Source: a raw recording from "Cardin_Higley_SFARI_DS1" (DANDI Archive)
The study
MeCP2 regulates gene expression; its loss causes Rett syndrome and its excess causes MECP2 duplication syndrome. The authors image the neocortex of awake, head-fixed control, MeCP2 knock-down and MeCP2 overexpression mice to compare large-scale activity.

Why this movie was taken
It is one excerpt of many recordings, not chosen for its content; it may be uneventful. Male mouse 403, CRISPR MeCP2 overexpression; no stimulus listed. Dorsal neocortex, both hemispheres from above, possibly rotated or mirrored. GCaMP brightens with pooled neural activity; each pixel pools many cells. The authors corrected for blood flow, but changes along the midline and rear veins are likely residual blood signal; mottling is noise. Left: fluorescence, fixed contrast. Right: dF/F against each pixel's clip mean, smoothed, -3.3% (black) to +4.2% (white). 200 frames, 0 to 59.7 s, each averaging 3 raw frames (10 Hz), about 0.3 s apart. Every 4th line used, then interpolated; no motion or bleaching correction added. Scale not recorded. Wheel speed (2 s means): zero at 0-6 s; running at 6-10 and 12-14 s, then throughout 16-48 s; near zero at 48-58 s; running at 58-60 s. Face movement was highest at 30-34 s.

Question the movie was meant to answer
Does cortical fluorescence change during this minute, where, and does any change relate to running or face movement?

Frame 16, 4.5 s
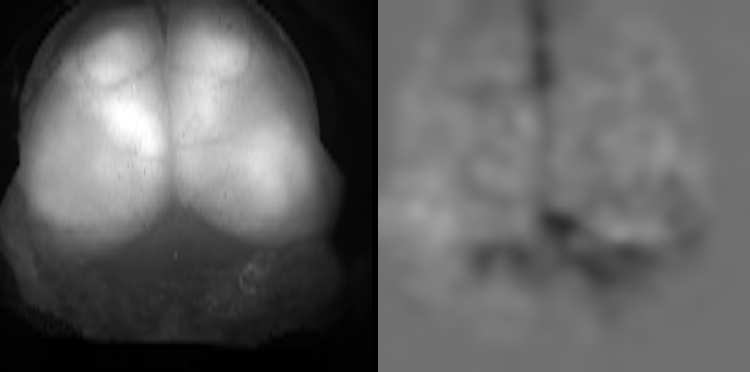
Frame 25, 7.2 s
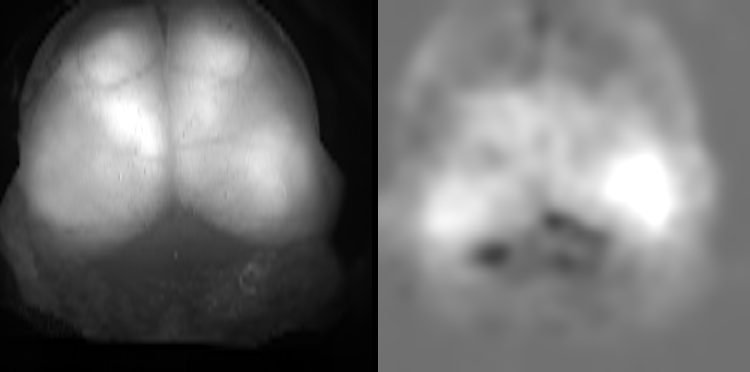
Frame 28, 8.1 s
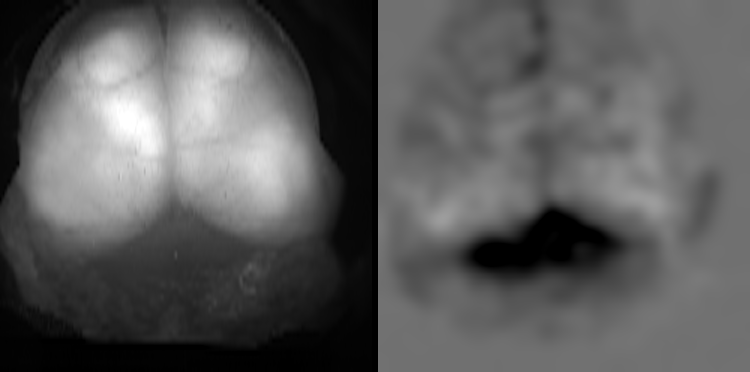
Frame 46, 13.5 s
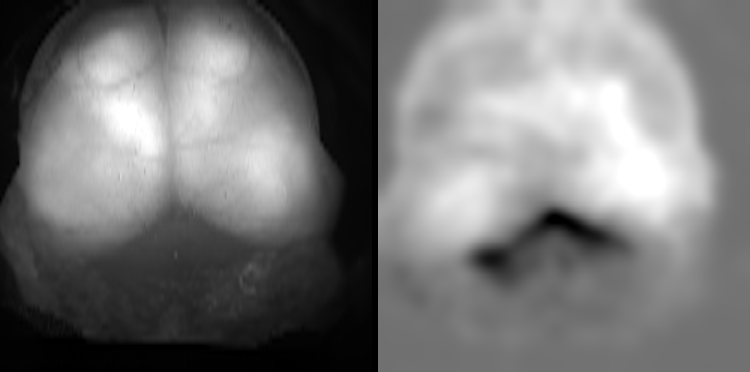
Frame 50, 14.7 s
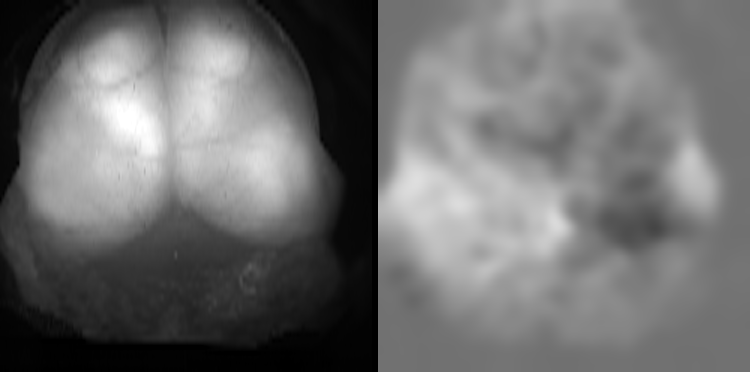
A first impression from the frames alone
Both rest-to-run transitions follow the same order: broad resting rise, trough, then paired posterolateral burst. Frames: at the start of the clip, cortex rises at 4.8-5.1 s with the wheel still, sinks by 6.0 s, then shows the paired posterolateral burst at 6.9-7.2 s. At the end it rises at 55.8 s, sinks to a deep trough at 57.9 s, then becomes active in paired posterolateral areas at 59.4-59.7 s. The 5.1 s rise already favours the same two posterolateral foci, with the same hemisphere stronger, like a small preview of the 7.2 s burst. The onset that followed a short, face-active pause (17.1 s) was frontal and central first. The notes treat each resting rise as an isolated fluctuation. Inference: an arousal or preparatory sequence may precede running after real rest, and the length of rest may select the onset pattern. Only two examples exist, and surges recur often enough for chance order. Blood and brain movement may deepen the 57.9 s trough.

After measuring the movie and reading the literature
Brain brightens, dips, then surges before running
In both stretches where this resting mouse began to run, its cortex brightened, dimmed and then lit up strongly towards the back, but a rise and dip are about as common at other times, so only the final surge is clearly tied to running.

Tests that cannot be run come first: aligning wheel, pupil and face at 10 Hz across whole recordings. Wheel and face are 2 s means here, so cause and exact order relative to movement are untested.

Seen: at 2 of 2 long-rest onsets in this movie the cortex brightens, dims, then lights up in paired posterolateral areas. It goes +1.4% (4.8 s), -1.3% (6.0 s), +2.0% (7.2 s); and later +1.4% (55.8 s), -2.0% (57.9 s), +1.8% when the clip ends. The two rises are unlike. The 5.1 s map matches its burst (r 0.82), with no clear stronger side. The 55.8 s rise is mainly one frame, strongest over the rear vein (r about 0.5). The 57.9 s trough disappears when vein and cerebellum are regressed out, whereas the rises and bursts remain.

Does the rise and trough announce running? It precedes 8 of 10 long-rest onsets across five mice, but 9.0 of 10 are expected at shifted times, and 122 of 153 resting moments without running show it. The fall before onset is not larger than chance (2.30 against 2.36%, P=0.60). The same test detects the rise after onset (2.65 against 1.87%, P=0.002). Bursts are posterolateral-weighted in 9 of 10 onsets, against 60% of 83 other peaks (P=0.002).

Evidence against my reading: among the 5 faster onsets, 4 follow a fall of at least 2.5%, against 22% of resting moments. Against shifts through the whole clip this is unremarkable (P=0.18). A strict post-hoc definition gave P=0.035 in the main movie, though it includes the running surge. With 10 onsets a modest effect could be missed. My earlier control of 23 of 26 rest troughs was partly circular and is replaced.

Rest length as selector is unsupported: short and long rests do not differ (P=0.23, n=4 and 10), and the 13.5 s onset after a short pause is posterolateral too.

The best account is ordinary: surges recurring every few seconds, then the known activation at running onset. The nearest paper I opened, PMC10592480, already describes transient visual-cortex activation at onset, twitch transients, resting fluctuations, and small pupil and whisking rises before running. PMC10238096 notes that selecting stillness before movement produces a pre-onset drop. What would be new, an ordered sequence chosen by rest length, is not supported. No paper on this dataset was found.

Averaging and excerpting cannot create the order, but they blur timing, clip one peak, cut the last burst and leave two examples. I claim nothing about MeCP2 groups.

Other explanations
1. A preparatory arousal sequence before running after real rest. The test it needs, 10 Hz wheel, pupil and face timing over full recordings, cannot be run here. For: 5.1 s map resembles 7.2 s map (r 0.82); large prior falls in 4 of 5 faster onsets against 22% of resting moments; published pupil and whisking rise slightly before locomotion (PMC10592480). Against: no excess over shifted times in all 10 onsets or in the 5 faster ones (P=0.60, 0.25); slower onsets 0 of 5 for falls of at least 2%. About 15%.
2. Fidgets, face movement or a false start make the resting rises. For: face movement is 39 at 4-6 s (30 before) and 44 at 54-56 s (32 before, 29 after). Cannot be timed with 2 s means. Compatible with the best explanation; about 50% for at least one rise.
3. Residual blood or brain motion. Vein and cerebellum share the 55.8 s flash and 57.9 s trough, and that trough vanishes after regression, while the bursts remain. Probably contributes to the second trough (about 60%); unlikely to make the PL bursts (about 5%).
4. Rest length selects the onset pattern. PL minus frontal after 2 s pauses: 1.2, -0.1, 0.4, 0.3 (n=4); after at least 4 s: -0.4 to 3.1 (n=10); P=0.23. The 13.5 s onset contradicts it. The same mouse's other onset (5.1 s, after at least 2 s of zero then slow wheel) is frontal-weighted, -1.0. About 10%.

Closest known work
PMC10592480 (opened, passages read; the closest): widefield mapping in awake mice. Same: transient visual-cortex activation at locomotion onset; broader sensory transients with twitches; fluctuations at rest; pupil and whisking rise slightly before running, and frontal variance starts to fall more than 2 s before; it mentions rapid preparatory transients before onset; it separates initial from sustained rest. Left as different: the passages read give no rise-trough-burst order and no sorting of onset pattern by rest length; not MeCP2 mice. Neither difference is supported as a finding here.
PMC10997332 (passages read): average widefield locomotion-onset maps activate dorsal cortex; different question.
PMC5883328 (passages read): V1 and auditory cortex depolarise at running onset, then hyperpolarise; no earlier rise in the passages read.
PMC10238096 (passages read): whisker-pad movement precedes walking by seconds; requiring 1 s of stillness caused a pre-onset drop, a selection effect relevant to the trough. Axons, not cortex-wide neurons.
PMC8802326 (passages read): fidgets drive spontaneous signals; muscle activity and intracranial pressure rise before locomotion.
PMC9512619 (passages read): fidgets broadcast across visual areas.
PMC11209646 (search abstract only): global cortical voltage follows arousal.

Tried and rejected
My earlier comparison of 8/10 onsets with 23/26 rest troughs is partly circular: those troughs were picked by 1% prominence, which favours a prior fall. Replaced by every resting moment: 96 of 153 unsnapped, 122 of 153 moved to the local minimum as onsets were; these moments overlap and 103 come from one movie. Unsnapped, the 8/10 rate is above 63%; snapped, it equals 80%.
Snapping raised the shifted expectation from 7.3 to 9.0; no excess either way.
Other thresholds: at 1.5, 2 and 2.5% falls, snapped onsets 6, 4, 4 of 10 against 7.8, 5.5, 3.8 expected. Rest moments: 119, 77, 33 of 153. Both main-movie onsets pass every setting printed in a check.
PL burst as exclusive to rest-to-run: rejected; about 37 s, during running, has r 0.80 with the 7.2 s map.
Slower onsets: rise afterwards only P=0.055.
Could processing make it? The clip-mean baseline shifts all frames alike and cannot create the order. Three-frame averaging and about 0.3 s sampling blur timing; the one-frame 55.8 s event is most exposed. The excerpt supplies only two long-rest onsets, cuts the second burst, and hides what preceded the first rest. Display clipping truncates the 7.2 s peak. Every pixel pools depth and scattered light, and residual blood remains. Wheel and face are 2 s means.

